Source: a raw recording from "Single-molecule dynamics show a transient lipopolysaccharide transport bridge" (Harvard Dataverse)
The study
The authors image single dye-labelled subunits (LptA, B, C, D or E) of the machine that carries lipopolysaccharide (LPS) from the inner to the outer membrane of bacteria, inferred to be live Escherichia coli.

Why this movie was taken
It is one of many recordings, made at about 0.1 s per frame for tracking spots, with induced cells and uninduced controls. Here the cells carry arabinose-inducible extra wild-type LptC, induced according to the file name (concentration unknown). Yellow to white: labelled LptB, the cytoplasmic ATPase of the inner-membrane complex (tag and dye unknown), in TIRF, which lights only the cell side next to the coverslip. Blue: cell bodies from one inverted phase-contrast still taken about 21 s earlier and repeated in every frame; it cannot show change and may be offset. 150 frames, 0.10 s apart, 0 to 15.2 s, from the start of a 51 s recording; no stimulus is recorded. Crop 30.7 µm wide, 0.080 µm per pixel, smoothed, static background subtracted, fixed contrast, no bleach or drift correction. Brightness and spot counts are not comparable between movies. Spots can vanish by bleaching, blinking or leaving the lit zone; some may be dye on the glass.

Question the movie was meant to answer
How do LptB spots behave over time, moving or staying in place, when extra LptC is induced?

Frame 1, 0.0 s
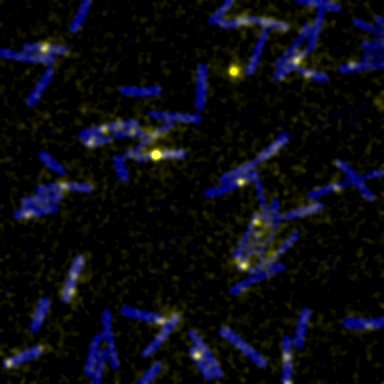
These rod-shaped cells, inferred to be E. coli, must keep supplying LPS to their outer membrane, and the Lpt machine does that work. In models from other work, an LptB dimer sits on the cytoplasmic face of the inner membrane, bound to LptF and LptG, and hydrolyses ATP to push LPS onto LptC. A periplasmic bridge of LptA then carries it to LptD and LptE, which insert it into the outer surface. Mobility should therefore report assembly: LptB in an unbridged inner-membrane complex can diffuse, whereas a bridge to the slow-moving outer membrane should hold it in place. Extra LptC could push this either way, by completing more complexes or by tying up LptA on LptC that lacks its partners.

At the start, labelled LptB appears as sparse spots, about one or two in many cells and none distinct in others, at poles and along the sides. Several cells also carry a fainter glow along their length, perhaps LptB moving too fast to form a spot in one exposure, out-of-focus label or autofluorescence. The brightest spot on a cell may hold several labels; an equally striking one lies off any cell outline and is probably dye on the glass. One frame cannot yet separate bridged from diffusing LptB.

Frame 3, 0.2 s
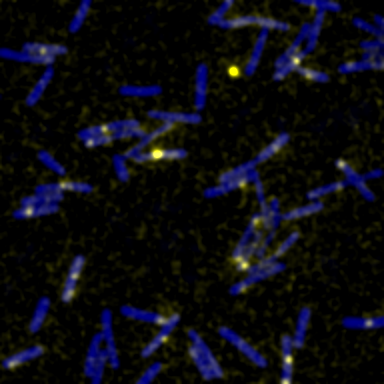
LptB already seems to behave in more than one way, though 0.2 s is too short to assign states. Several spots hold position through consecutive exposures, including the brightest cell-associated one and one at a cell end in the crowded central group, as a complex anchored by a bridge would. An inner-membrane complex diffusing at a typical 0.1 µm²/s (a value from other membrane proteins) would cover only about 0.3 µm in this time, roughly one spot width, so slow diffusion is not excluded.

Other LptB signals are less steady. A bright spot on one of two adjacent cells is lost within a single 0.1 s step and stays absent, with no obvious spot nearby to account for it. Abrupt loss fits bleaching or blinking of very few dyes, but rapid movement out of the lit zone is possible. Conversely, label brightens at the tip of one crossed cell, perhaps LptB arriving or slowing there, or a dye recovering.

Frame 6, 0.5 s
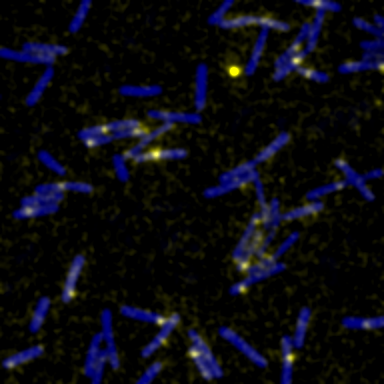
LptB spots that seemed lost now come back in place, so short dark intervals need not mean departure. The bright spot that vanished from one of two adjacent cells at 0.1 s is visible again at 0.4 s within about 0.2 µm, as a blinking dye on retained LptB would be; a second molecule reaching the same place is possible. On a cell just above the central group, a spot present since the first exposure dims at 0.2 s, brightens at 0.3 s and has almost gone by 0.5 s. Label at the crossed cell's tip dims but stays where it was.

Spots near the ends of cells in the central group keep their places to within about a spot width, as expected if bridges anchor the complexes, though 0.3 s still cannot exclude slow diffusion. The brightest cell-associated spot also stays put while dimming, as if a cluster of several labels were losing some to bleaching or blinking. Of two spots about 0.7 µm apart at neighbouring cell ends, one is lost between 0.3 and 0.4 s while the other persists, so nearby molecules can behave independently.

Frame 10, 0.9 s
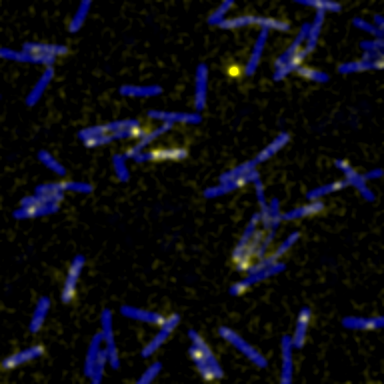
Some LptB again stays put while its label flickers. Near the pole of the lowest cell in the central group, a spot is lost at 0.7 s but returns within about a spot width by 0.8 s. A spot in the cell cluster just above does the same, and label has persisted at the crossed cell's tip since 0.1 s. Return to one site favours a blinking dye on anchored LptB, although a second molecule reaching a preferred site is possible. The steady spot at the central group's lower end has lasted the whole 0.4 s.

The brightest cell-associated spot changes differently: it holds until 0.8 s, while signal spreads along one half of its cell, and by 0.9 s the spot is weaker within a band about 2.5 µm long. Perhaps LptB is being released, but one 0.1 µm²/s complex could not cover that distance so fast. Several molecules, or faster unbound LptB, fit better.

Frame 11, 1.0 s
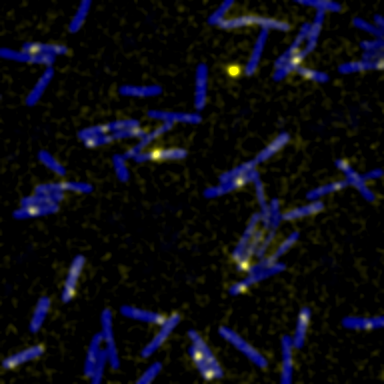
LptB in the brightest labelled cell is concentrated at its old site again, so my idea that it was being released now looks too simple. The band along half the cell fades within 0.1 s, while a compact spot brightens at the band's inner end, within a spot width of where the earlier spot sat. One possibility is that unbound LptB sweeps through the cytoplasm and is retained again at this site. At about 10 µm²/s, typical of small soluble proteins in other work, it would cover roughly 1.4 µm per exposure. Alternatively, anchored LptB never left: its dyes flickered while separate mobile molecules or free dye moved through the lit zone.

The central group looks similar: glow along its cells fades as the persistent spot at its lower end sharpens, while the neighbouring spot weakens. Elsewhere, several LptB spots keep their places, but one at the end of the paired cells dims sharply, by bleaching, blinking or departure.

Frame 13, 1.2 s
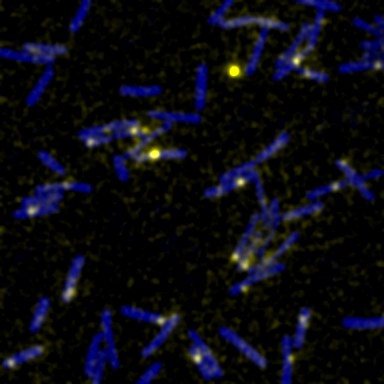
LptB keeps its recurrent sites over this interval, and anchoring still explains that better than free diffusion. At the lower end of the central group, the LptB spot that had weakened by 1.0 s is bright again at the same cell end by 1.1 s and stays. Its neighbour, about 1 µm away, dims but remains in place, so one molecule hopping between the two ends is unlikely. In the brightest labelled cell, LptB stays concentrated within about 0.2 µm of its site and brightens while the band stays faint, possibly by retaining more LptB or through dyes recovering.

Other LptB is lost quickly. A spot in the upper-left cells vanishes by 1.1 s, leaving only faint glow, and one of two in a lower cell pair fades over 0.2 s while the other persists. Bleaching, blinking and release all fit. A spot also appears about 0.7 µm from one at a cell end. Both are visible together, and the newcomer lies outside the old outlines, so it may be dye on the glass.

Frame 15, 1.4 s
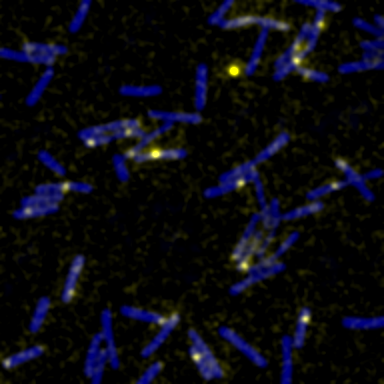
LptB shows possible diffusive motion beside a site that holds still. In the adjacent cells above the brightest labelled cell, the LptB spot near the right-hand cell ends shifts steadily by about 0.5 µm in 0.2 s while dimming, whereas the spot at the opposite end keeps its place, which argues against drift. The step implies roughly 0.3 µm²/s, plausible for unbridged inner-membrane complexes, but one molecule fading as another appears would look similar. The outlying newcomer disappears, so it was brief whether on glass or in a displaced cell.

LptB in the brightest labelled cell stays within a spot width of its site, still consistent with anchoring. In the upper-right group, label appears next to a persistent spot and brightens over two exposures at another point nearby, perhaps arriving LptB or recovering dyes. The flickering spot near the lowest central cell's pole is lost again by 1.3 s; its return would again favour blinking at an anchored site.

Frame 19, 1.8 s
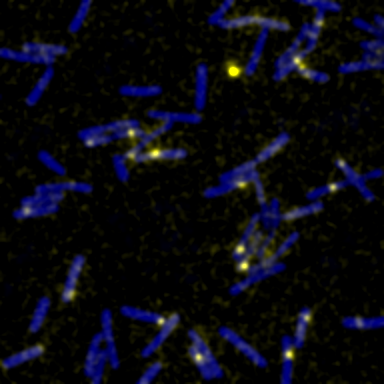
LptB returns to sites that had gone dark. In the vertical cell near the lower right, a spot bright from 0.0 to 0.6 s reappears at 1.7 s within a spot width and brightens in place at 1.8 s. A weaker spot forms in a cell to its right, about 0.8 µm from where label was last seen at 1.1 s. A dye recovering on retained LptB fits the first best; renewed capture or entry into the lit zone is possible for both.

In the central group, LptB next to the steady lower-end spot sharpens while its peak moves about 0.7 µm along the cell between 1.4 and 1.8 s. It passes through intermediate positions while its neighbour does not move, so a slowly diffusing complex fits better than one site fading as another brightens.

The LptB I read as possibly diffusing in the adjacent cells now dims, then brightens again within about a spot width, so it has paused or was flickering. The brightest cell's site likewise dims at 1.7 s and partly recovers. The spot near the lowest central cell's pole has not returned, leaving anchored blinking there unconfirmed.

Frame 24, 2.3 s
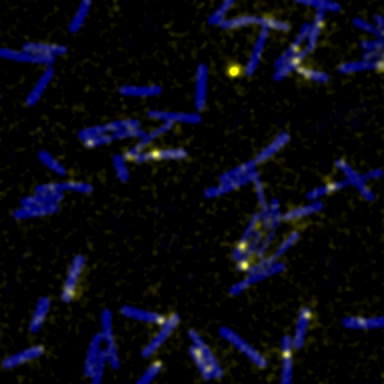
LptB at fixed and at slowly moving places now separates within one group of cells, still suggesting at least two populations. At the central group's lower end, the steady spot stays within about 0.1 µm, while the spot beside it, which had been shifting, creeps another 0.3 µm the same way by 2.3 s. Both dim around 2.0 to 2.2 s, as glow rises between the cells, then sharpen. Continued motion next to a still neighbour favours an unbridged, slowly diffusing complex. The brightest cell's site again dims and recovers in place.

LptB in the vertical lower-right cell stays near the site it reoccupied at 1.7 s, as expected for a retained complex with flickering dyes.

Elsewhere, LptB signal in the cluster above the central group fades by 2.0 s and does not return, and the possible diffuser in the adjacent cells flickers, then disappears while its partner stays. A pole of the bottom-edge cell gains a spot by 2.2 s. Arrival and release, or dye recovery and bleaching, fit equally well.

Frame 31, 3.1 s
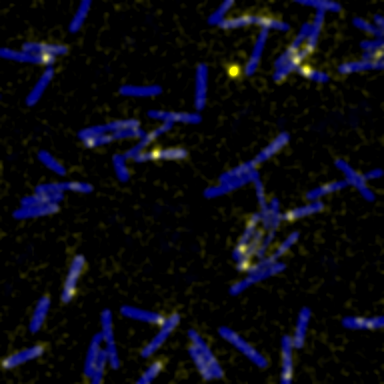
Mobile LptB may be settling at a new site in the upper-right group. In the cell touching the long-lived spot, LptB label first spreads along about 1.5 µm, narrows or splits by 2.9 s, then forms one bright compact spot at 3.1 s, while the neighbouring site holds. Several labels slowing together or an existing cluster regaining signal would fit; the compact state is too new to call capture.

In the vertical lower-right cell, LptB stays lit near its site until 2.8 s, drifting by about 0.3 µm, and fades by 3.0 s. A second spot about 2 µm away appears at 2.8 s while the first is still visible, and it lasts to 3.1 s. Two labelled molecules are therefore present, and no jump between the places is needed.

LptB at the brightest cell's site and at the central lower end flickers in place, still favouring anchoring. The crossed cell's spot fades to a faint one, and the spot in the lower adjacent cells is lost.

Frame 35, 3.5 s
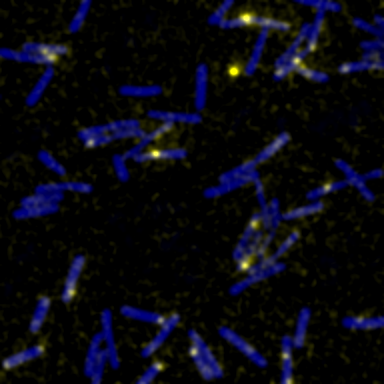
LptB that had concentrated at the new site in the upper-right group does not stay, so this was not lasting capture. The compact spot holds in place for about 0.2 s, then weakens at 3.4 s into glow along the same cell by 3.5 s, while its neighbour persists. Release into a mobile pool fits, although bleaching could have removed most of the spot over glow already there.

LptB instead localises in the long cell at the top edge. A spot already bright at 3.0 s dips at 3.1 s, then brightens to 3.5 s without shifting, while a weaker one about 1.5 µm along the cell fades by 3.2 s. Dyes recovering on a retained complex fit the early dip, though further recruitment is possible.

In the central group, the spot that had been shifting beside the steady lower-end site is lost between 3.3 and 3.4 s, within one exposure, as a bleaching or blinking dye would be. A spot about 2 µm away was already bright, so a hop is unlikely. The steady lower-end site and the brightest cell's site hold, still favouring anchoring.

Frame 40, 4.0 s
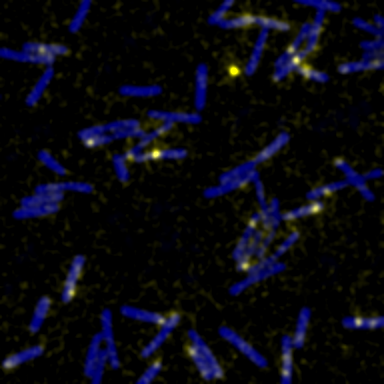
LptB that was localised in the long top-edge cell does not stay. Its site dims from 3.7 s and by 3.9 s leaves glow along the cell, so this stay lasted under a second. Release of LptB would explain this, as would dye loss over glow already present.

In the upper-right group, the long-lived LptB site holds while label reappears in the touching cell at 3.7 s, weakens, then returns at 3.9 s. A third spot on the opposite side also persists to 4.0 s. Repeated rebinding or blinking at retained complexes both fit.

LptB also concentrates near one pole of the cell right of the central group, strengthening to 4.0 s while its peak shifts inward by about a spot width, perhaps a slowly moving complex. The crossed cell's tip regains label, so that site recurs rather than being lost. In the vertical lower-right cell, two spots about 1.4 µm apart are both visible at 3.9 s, again two labelled molecules. The brightest cell's site stays put, continuing to favour anchoring there.

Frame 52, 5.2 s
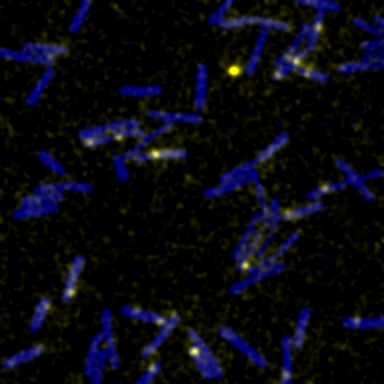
LptB takes up a new fixed position in the adjacent cells above the brightest labelled cell. A spot appears there at 4.9 s in a single exposure, at the edge of the lower cell, and has not moved by 5.2 s. Capture of a complex, a dye recovering, or dye landing on the glass beside the cell would all fit.

In the cell right of the central group, LptB near the far pole fades by 4.3 s. Label near the opposite end, about 2 µm away, was already faintly visible with it at 4.2 s and brightens by 4.8 s, so these are separate molecules rather than one crossing.

LptB in the vertical lower-right cell moves about 0.5 µm along the cell and back between 4.0 and 5.2 s through intermediate positions, as a slowly diffusing membrane complex would.

In the upper-right group, the long-lived LptB site persists; the third spot is lost, while a site farther up, lit earlier from 1.3 to 3.0 s, recurs from 4.2 s. The brightest cell's site stays put as glow along half the cell fluctuates without a clear relation to it. The central lower-end site also holds, still favouring anchoring.

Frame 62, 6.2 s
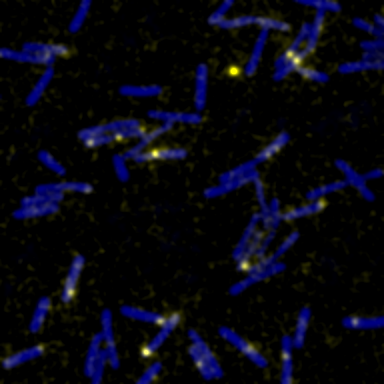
LptB keeps alternating between short stays and long-lived retention. In the upper-right group, label in the touching cell sharpens by 5.5 s and fades into glow by 5.9 s, while the long-lived site beside it holds. A second spot then resolves about 0.7 µm from that site by 6.2 s, perhaps another LptB arriving or a dye recovering.

In the cell right of the central group, label is still near the end facing the group at 5.5 s, weakens, then appears at the far pole by 6.2 s, nearly 3 µm away. That again argues against one membrane-diffusing complex; separate binding events or blinking dyes fit better.

New LptB spots form at a pole in the lower cell pair, brightening from 6.0 to 6.2 s, and partway along a cell to its right, from 5.9 s. The crossed-cell spot, bright at 5.9 s, is lost.

The spot that appeared in the adjacent cells at 4.9 s has now kept its place for over a second, so it is not a brief flicker. The brightest cell's and central lower-end sites also hold, continuing to favour anchoring.

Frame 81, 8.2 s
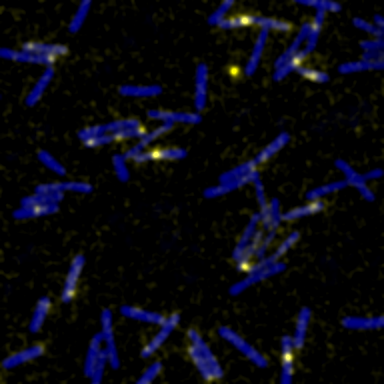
LptB at one fixed site is lost abruptly. In the lower cell pair, the spot near the junction has kept its place since 0.0 s and disappears within one exposure, between 8.1 and 8.2 s. A single-step loss after 8 s without movement fits bleaching of one or few dyes on an anchored complex, though release is possible. The pole spot of the neighbouring cell, held since about 6 s, is dimmed to about half at 8.2 s but still in place.

In the long top-edge cell, LptB appears by 6.6 s, is lost at 7.5 s and returns at nearly the same point by 7.8 s, favouring blinking or repeated capture; by 8.2 s two spots about 1 µm apart are visible. In the cell right of the central group, label occupies both ends at once at 6.5 and 7.5 s, so separate molecules are present. The far one then shifts gradually inward by about 0.5 µm, as a slow membrane complex might.

In the upper-right group, the second spot vanishes by 6.5 s while the long-lived LptB site stays. The brightest cell's and central lower-end sites also flicker in place, but the probable dye on the glass does too, so dimming alone is not evidence that LptB leaves.

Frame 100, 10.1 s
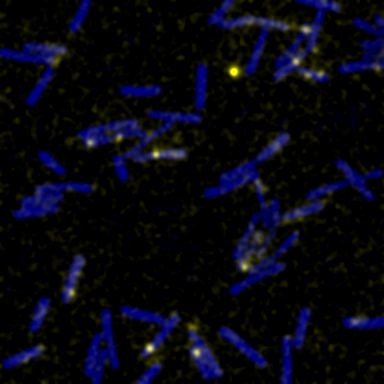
LptB at the pole of the lower cell pair stays through deep dimming, so dim intervals need not be departures. Label there is bright again by 8.5 s, fades almost away by 9.6 s and is strong at 10.1 s, all within about 0.4 µm. Blinking on retained LptB explains this well; repeated capture is possible.

In the cell touching the long-lived upper-right site, LptB moves and stays side by side. Broad label at 8.2 s resolves by 8.8 s into a spot that does not move and another that works outward, reaching about 1 µm from it by 10.1 s. At least two complexes are present, one apparently unbridged and slowly diffusing.

LptB at the brightest cell's site dims sharply at 9.2 s and partly recovers in place, while glow remains along half the cell. The probable glass dye dims then too, but the long-lived upper-right site does not, so a field-wide focus change is unlikely.

Other LptB is not retained: the top-edge spot gives way to glow by 9.0 s, and those in the vertical lower-right cell and left cluster disappear.

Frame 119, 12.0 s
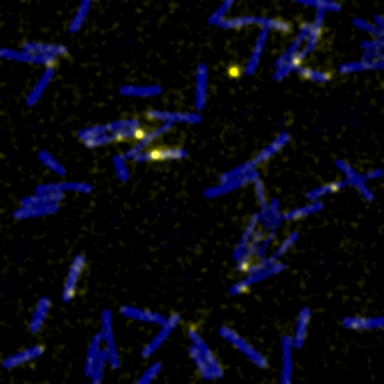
LptB is again concentrated at a cell end where it had seemed lost. In the adjacent cells above the brightest labelled cell, label reappears faintly near the right-hand ends at 10.4 s, strengthens by 11.0 s, dips, then is bright at 12.0 s. Its peak wanders over about 0.4 µm meanwhile, whereas the two fixed spots in the same cells keep their places, so loosely held or slowly diffusing LptB fits better than a rigid anchor. LptB at the brightest cell's site brightens in place too. At 11.7 s it dims as its neighbour recovers, so focus alone is unlikely to drive both.

On one of the crossed cells, LptB recurs partway along from 10.2 s and drifts about half a micrometre toward the crossing by 12.0 s, slow enough for a membrane complex.

Other stays are brief: the top-edge cell's spot lasts from about 10.9 to 11.7 s, and the lower pair's pole spot is gone by 10.7 s. The upper-right and central lower-end sites hold, still suggesting anchoring.

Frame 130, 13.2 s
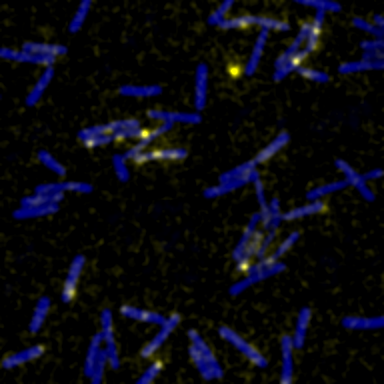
LptB near the right-hand ends of the adjacent cells keeps moving slowly as well as flickering. Its spot shifts stepwise by about 0.5 µm, mostly after 12.4 s, dimming and then brightening by 13.2 s, while the brightest cell's site stays within a spot width. Intermediate positions favour an unbridged or loosely held complex at very roughly 0.04 µm²/s, slower than the 0.13 µm²/s measured for the inner-membrane protein TatA (PMC4276291).

LptB at the brightest cell's site dims sharply by 12.2 s but remains in place, with glow along the cell by 13.2 s; anchoring with dye loss or partial release fits.

Shorter stays continue. Inside the central group, label concentrates at 12.6 s, elongates, then becomes diffuse by 13.0 s, perhaps LptB slowing and escaping. The crossed cell's drifting spot is lost by 12.6 s. An upper-right LptB spot persists from about 12.8 s, while the long-lived site there and the central lower-end site hold.

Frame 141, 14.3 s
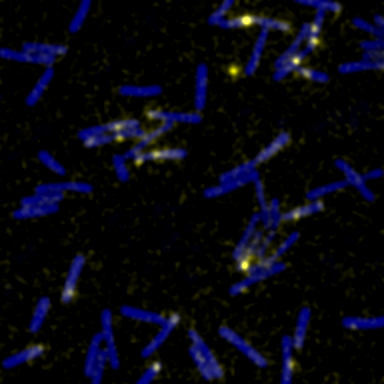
LptB near the right-hand ends of the adjacent cells now holds within about a spot width while it dims, and is lost between 13.9 and 14.3 s. The slow movement I favoured there therefore did not continue; retention followed by dye loss or release fits. In the upper of those cells, another LptB spot shifts gradually by about 0.8 µm along its cell between 13.2 and 14.3 s, while the spot that appeared at 4.9 s stays fixed beside it, which favours a slowly diffusing complex.

In the upper-right group, LptB lights two points a little over 1 µm apart, both visible at 13.5 s and again from 13.9 s as each flickers, so at least two labelled molecules are present.

LptB in the long top-edge cell brightens by 13.7 s, dips and recovers, consistent with recruitment or recovering dyes. Right of the central group, label at the far pole at 14.1 s is replaced by a spot about 2 µm inward at 14.3 s, too fast for one membrane complex. The brightest cell's, long-lived upper-right and central lower-end sites hold, favouring anchoring.

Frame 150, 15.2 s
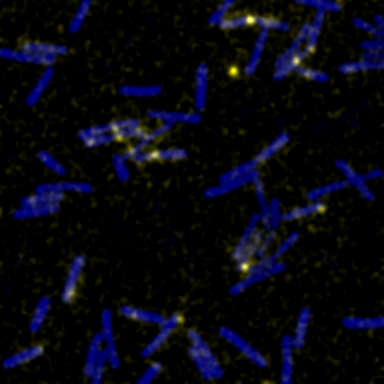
LptB reappears near the right-hand ends of the adjacent cells, so the loss I reported there was probably a dark interval or was followed by recapture. Label is faint at 14.5 s, compact and bright from 14.6 to 15.0 s, then elongates and weakens by 15.2 s, perhaps loosely held LptB escaping.

In the top-edge cell, LptB stays localised longer than in its earlier stays but shifts by about 0.5 µm around 14.6 s, so it is not rigidly held. An upper-right spot shifts about 0.6 µm between 14.7 and 14.9 s, then holds beside the unmoving long-lived site, as a mobile complex pausing would. Right of the central group, label returns to the far pole by 14.9 s and remains.

The brightest cell's and central lower-end sites flicker but hold, still favouring anchoring, as does the spot gained at 4.9 s in the adjacent cells. LptB thus shows lasting retention alongside slow movement. Uninduced recordings contain both kinds of spot too, so neither can be attributed to extra LptC.

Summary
In models from other work, LptB hydrolyses ATP to drive LPS through LptF, LptG and LptC onto a periplasmic LptA bridge. Bridged LptB should stay in place, while unbridged LptB should diffuse.

LptB showed both behaviours. Five spots on cells stayed within about 0.1 µm from 0.0 to 15.2 s: in the brightest labelled cell, the upper-right group, the central group's lower end, the left end of the adjacent cells and an isolated cell at the left. A sixth fixed spot was lost in one step after 8.1 s, and a seventh appeared in one step at 4.9 s and stayed to the end. Many other spots wandered gradually by 0.5 to 1 µm along their cells over one to several seconds, at roughly 0.04 µm²/s on average, as beside the central group's lower-end site from 1.0 to 2.3 s and near the right-hand ends of the adjacent cells from 10.4 to 13.2 s. Apparent jumps of 2 to 3 µm probably involved separate molecules; in some, both places were lit at once. The population is mixed, without an obvious overall shift.

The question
This movie answers the question in part: with extra LptC induced, some LptB stays in place and some moves slowly. The fixed spots scatter about 0.05 µm, no more than the probable dye on the glass, and do not spread with time, as bridge-anchored complexes would behave. They overlie or touch cells, which cover only about 14% of the field, so most are unlikely to be glass dye. Stationarity alone does not prove a bridge, since clusters or other tethers could also hold LptB. The mobile spots spread steadily with time up to 0.8 s, which blinking between fixed neighbours would not readily produce. Dwell times are unreliable, since dark intervals were followed by returns. Two uninduced recordings contain fixed and mobile spots as well, and so few spots cannot show whether extra LptC changes their proportions.

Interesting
First, the mobile LptB is slow: about 0.04 µm²/s, against 0.13 for the inner-membrane protein TatA and 0.4 for a single-helix model protein (PMC4276291). It may be drag from the full LptB2FGC complex, a partial bridge, or alternation between bound and free. I am fairly sure of the slowness, not its cause; blur over 0.1 s exposures would also hide faster LptB. Track LptB and LptF together at shorter exposures, with and without LptA depletion.

Second, fixed spots can begin and end in one step, as at 4.9 and 8.1 s. That could be capture and release of single complexes, or a dye recovering and bleaching; the 4.9 s spot lies at a cell edge and could be dye landing on the glass. My confidence is low. Compare step times in fixed cells and at lower laser power.

Third, cells differ: two isolated cells in the upper half show no distinct spot in any exposure, while others carry lasting sites. Sparse labelling explains this most simply; uneven LptB expression or induction is possible. I am fairly sure of the difference. Measure total LptB and LptC per cell, with denser labelling.

